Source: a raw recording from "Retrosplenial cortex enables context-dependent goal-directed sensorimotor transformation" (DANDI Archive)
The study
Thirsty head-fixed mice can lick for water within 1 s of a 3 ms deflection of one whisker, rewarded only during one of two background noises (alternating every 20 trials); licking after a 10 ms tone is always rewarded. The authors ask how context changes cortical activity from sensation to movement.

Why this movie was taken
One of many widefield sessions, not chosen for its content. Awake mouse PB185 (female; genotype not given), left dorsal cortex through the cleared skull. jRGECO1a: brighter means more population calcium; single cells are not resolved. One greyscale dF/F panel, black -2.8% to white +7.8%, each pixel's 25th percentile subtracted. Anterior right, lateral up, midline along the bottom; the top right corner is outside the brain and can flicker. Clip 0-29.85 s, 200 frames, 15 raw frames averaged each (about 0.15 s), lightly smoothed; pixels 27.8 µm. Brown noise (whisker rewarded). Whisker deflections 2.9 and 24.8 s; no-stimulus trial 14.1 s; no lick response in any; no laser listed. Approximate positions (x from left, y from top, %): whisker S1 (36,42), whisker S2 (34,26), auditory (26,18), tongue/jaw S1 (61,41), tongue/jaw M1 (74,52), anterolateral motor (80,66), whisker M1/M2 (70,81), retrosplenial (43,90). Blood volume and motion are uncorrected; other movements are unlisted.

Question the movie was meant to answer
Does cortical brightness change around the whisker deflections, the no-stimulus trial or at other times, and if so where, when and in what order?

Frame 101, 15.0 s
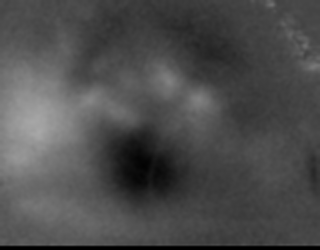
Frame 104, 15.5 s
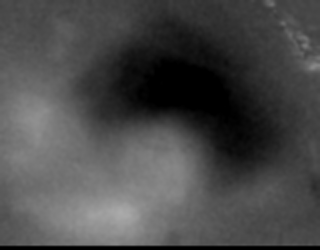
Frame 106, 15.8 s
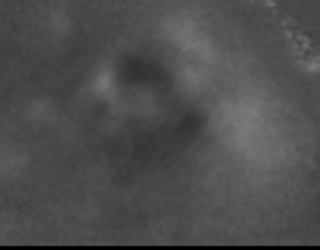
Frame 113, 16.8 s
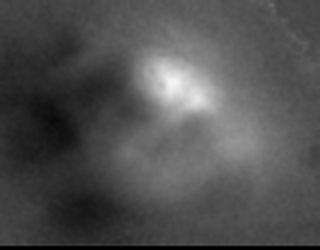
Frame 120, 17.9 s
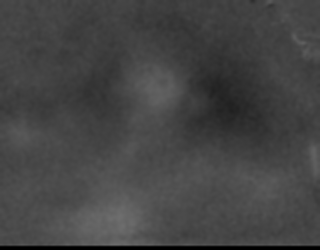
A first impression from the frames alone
Single body-part territories go silent as compact patches that resemble their active patches. Seen: a rounded trough occupies the snout area at 16.2, 18.8 and 23.9 s, close to where a compact bright focus appears at 21.6 s. At 15.0 s a rounded trough sits in the limb area that surged at 3.5-4.3 s, while nearby facial foci and visual cortex are active. Inference: body-part modules may gain and lose drive as units, so the negative events are as informative as the bursts. Candidates are local OFF states in an inattentive awake animal, withdrawn thalamic drive when a body part stops moving, or active inhibition. The sign alone cannot separate them.

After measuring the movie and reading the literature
Touch-cortex patches briefly dim in awake mice
In awake mice, patches of touch and visual cortex about 1.3-1.5 mm across dim for a few tenths of a second, but their shapes are no more repeatable than the cortex's ordinary spatial correlation and lopsided brightness changes would produce.

Awake sensory cortex never idles evenly: groups of neurons rise and fall together, slowly and over patches about the size of a body-part map. The first reader saw dark patches over probable snout and limb cortex and proposed that map territories fall silent as units.

The dark patches are there. All four named frames show one, 2.1-2.6% below each pixel's usual low level while the rest of cortex is near it. They are absent as snout events from one calcium-insensitive control and do not follow the visible vessel. Similar patches occur in three other calcium movies, covering three mice in all. Body-part names are inferred from approximate atlas positions.

The missing test was whether their shape needs modules. It came out against the claim. Dark patches overlap bright ones no more than in surrogates with the same spatial covariance (0.53 in both). Chosen snout troughs share a striking outline (0.82), but the best five bright events do nearly as well (0.80), and surrogates that keep each pixel's skewed distribution reach 0.73-0.82. Over all events, outline reuse exceeds those surrogates in 0 of 4 clips. Picking round examples makes the match.

Dark patches are larger than bright ones of equal amplitude in 4 of 4 no-laser clips. A signal with sharp bright peaks would do this by itself: skew-keeping surrogates explain it in 2 of 4, including this movie. Without the spatial filter the ratio reverses in one clip, it varies between halves, and snout events alone reverse in PB178. The limb example is one event that matches part of the earlier surge (0.47-0.59).

The best account is the low phase of ordinary slow population activity, most of whose power lies below 1 Hz. Whether firing stops cannot be told from these movies. Compared with cortex around a silencing laser in the same mouse, spontaneous minima were deeper in two regions and shallower in three, and movie zeros differ. Deep negatives are fewer than in Gaussian surrogates. Movement offset, thalamic withdrawal and inhibition are untested because video and electrical recordings were not available. Averaging and baseline subtraction are linear and would not create the patches, but they hide events shorter than 0.15 s.

The passages read in the source paper do not describe such patches. The nearest paper opened, Jacobs 2020 (PMC7758730), reports predominantly global low-frequency fluctuations in task mice; local OFF periods in waking animals are known. What remains is a description of single dark patches. Multi-unit recording across the snout outline with face video would settle whether any are silent.

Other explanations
1. True local silence (Down/OFF state), about 15% as something beyond an ordinary low phase. For: in a laser session of the same mouse, spontaneous minima reach or pass those around the laser spot in tongue/jaw S1 (-3.5 vs -2.4%) and S2 (-2.0 vs -1.5%). Against: they are shallower in limb (-1.7 vs -2.6%), visual (-2.4 vs -3.1%) and retrosplenial (-1.6 vs -1.7%); zeros differ between movies, and negative extremes beyond 3 SD are fewer than in Gaussian surrogates, 0.0021 vs 0.0054 in the main clip and fewer in the other three calcium clips.
2. Withdrawn drive when a body part stops moving: untested without video. The limb trough (14.4-15.2 s) came about 8-9 s after the limb surge ended, which speaks against simple offset.
3. Active inhibition: untested; bright neighbours at f101 and f128, little at f109 and f160.
4. Blood, motion, bleaching: below 5% as the whole cause. Corner flicker at f109, 126, 160 is ordinary (0.13-0.16, median 0.16); f101 is 0.22 and f138 0.37 against a 95th percentile of 0.39. Slow blood contributions remain uncorrected.
5. Processing: 15-frame averaging and per-pixel baseline subtraction are linear and cannot make one sign compact, but averaging hides shorter structure, the percentile zero guarantees negative frames, and the black limit clips deep troughs. The spatial high-pass matters for the size ratio (1 of 4 reverses without it). Choosing a 30 s excerpt and round examples does produce the striking outline match.

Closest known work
Nearest opened: PMC7758730 (Jacobs 2020, passages read), widefield calcium in task mice, low-frequency fluctuations that grow with disengagement and are predominantly global. Same: slow population fluctuation in awake task mice. Differs: haemodynamic correction, power rather than single troughs, 3-6 Hz emphasis. What is left as new is only a description of individual dark patches.
PMC6331430 (passages read): quiet wakefulness shows large slow Vm fluctuations; thalamic block gives Down-like states in wS1. Differs: cells or single sites.
PMC12632314 (passages read): induces OFF periods in awake mice; cites local sleep in awake rats (Vyazovskiy 2011, not opened). Differs: electrodes, imposed states.
PMC10015011 (passages read): voltage imaging, more local sources and sinks in awake cortex. Differs: wave classes.
PMC4686423 (search abstract only): thalamic reticular activation induces local slow waves.

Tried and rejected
My own first reading, a reused border and sign-asymmetric patch size, was tested with skew-keeping surrogates and a no-high-pass version and largely rejected. Also: positive and negative event maps correlate at rho 0.70, below surrogates 0.81. No clear rebound after troughs in event averages, though f109 is followed by a bright focus at f112. No excess of deep troughs. First tdTomato mask included the dark frame edge and gave false patches; replaced by an interior mask. Laser-depth comparison mixed, 2 of 5 suppressed regions.

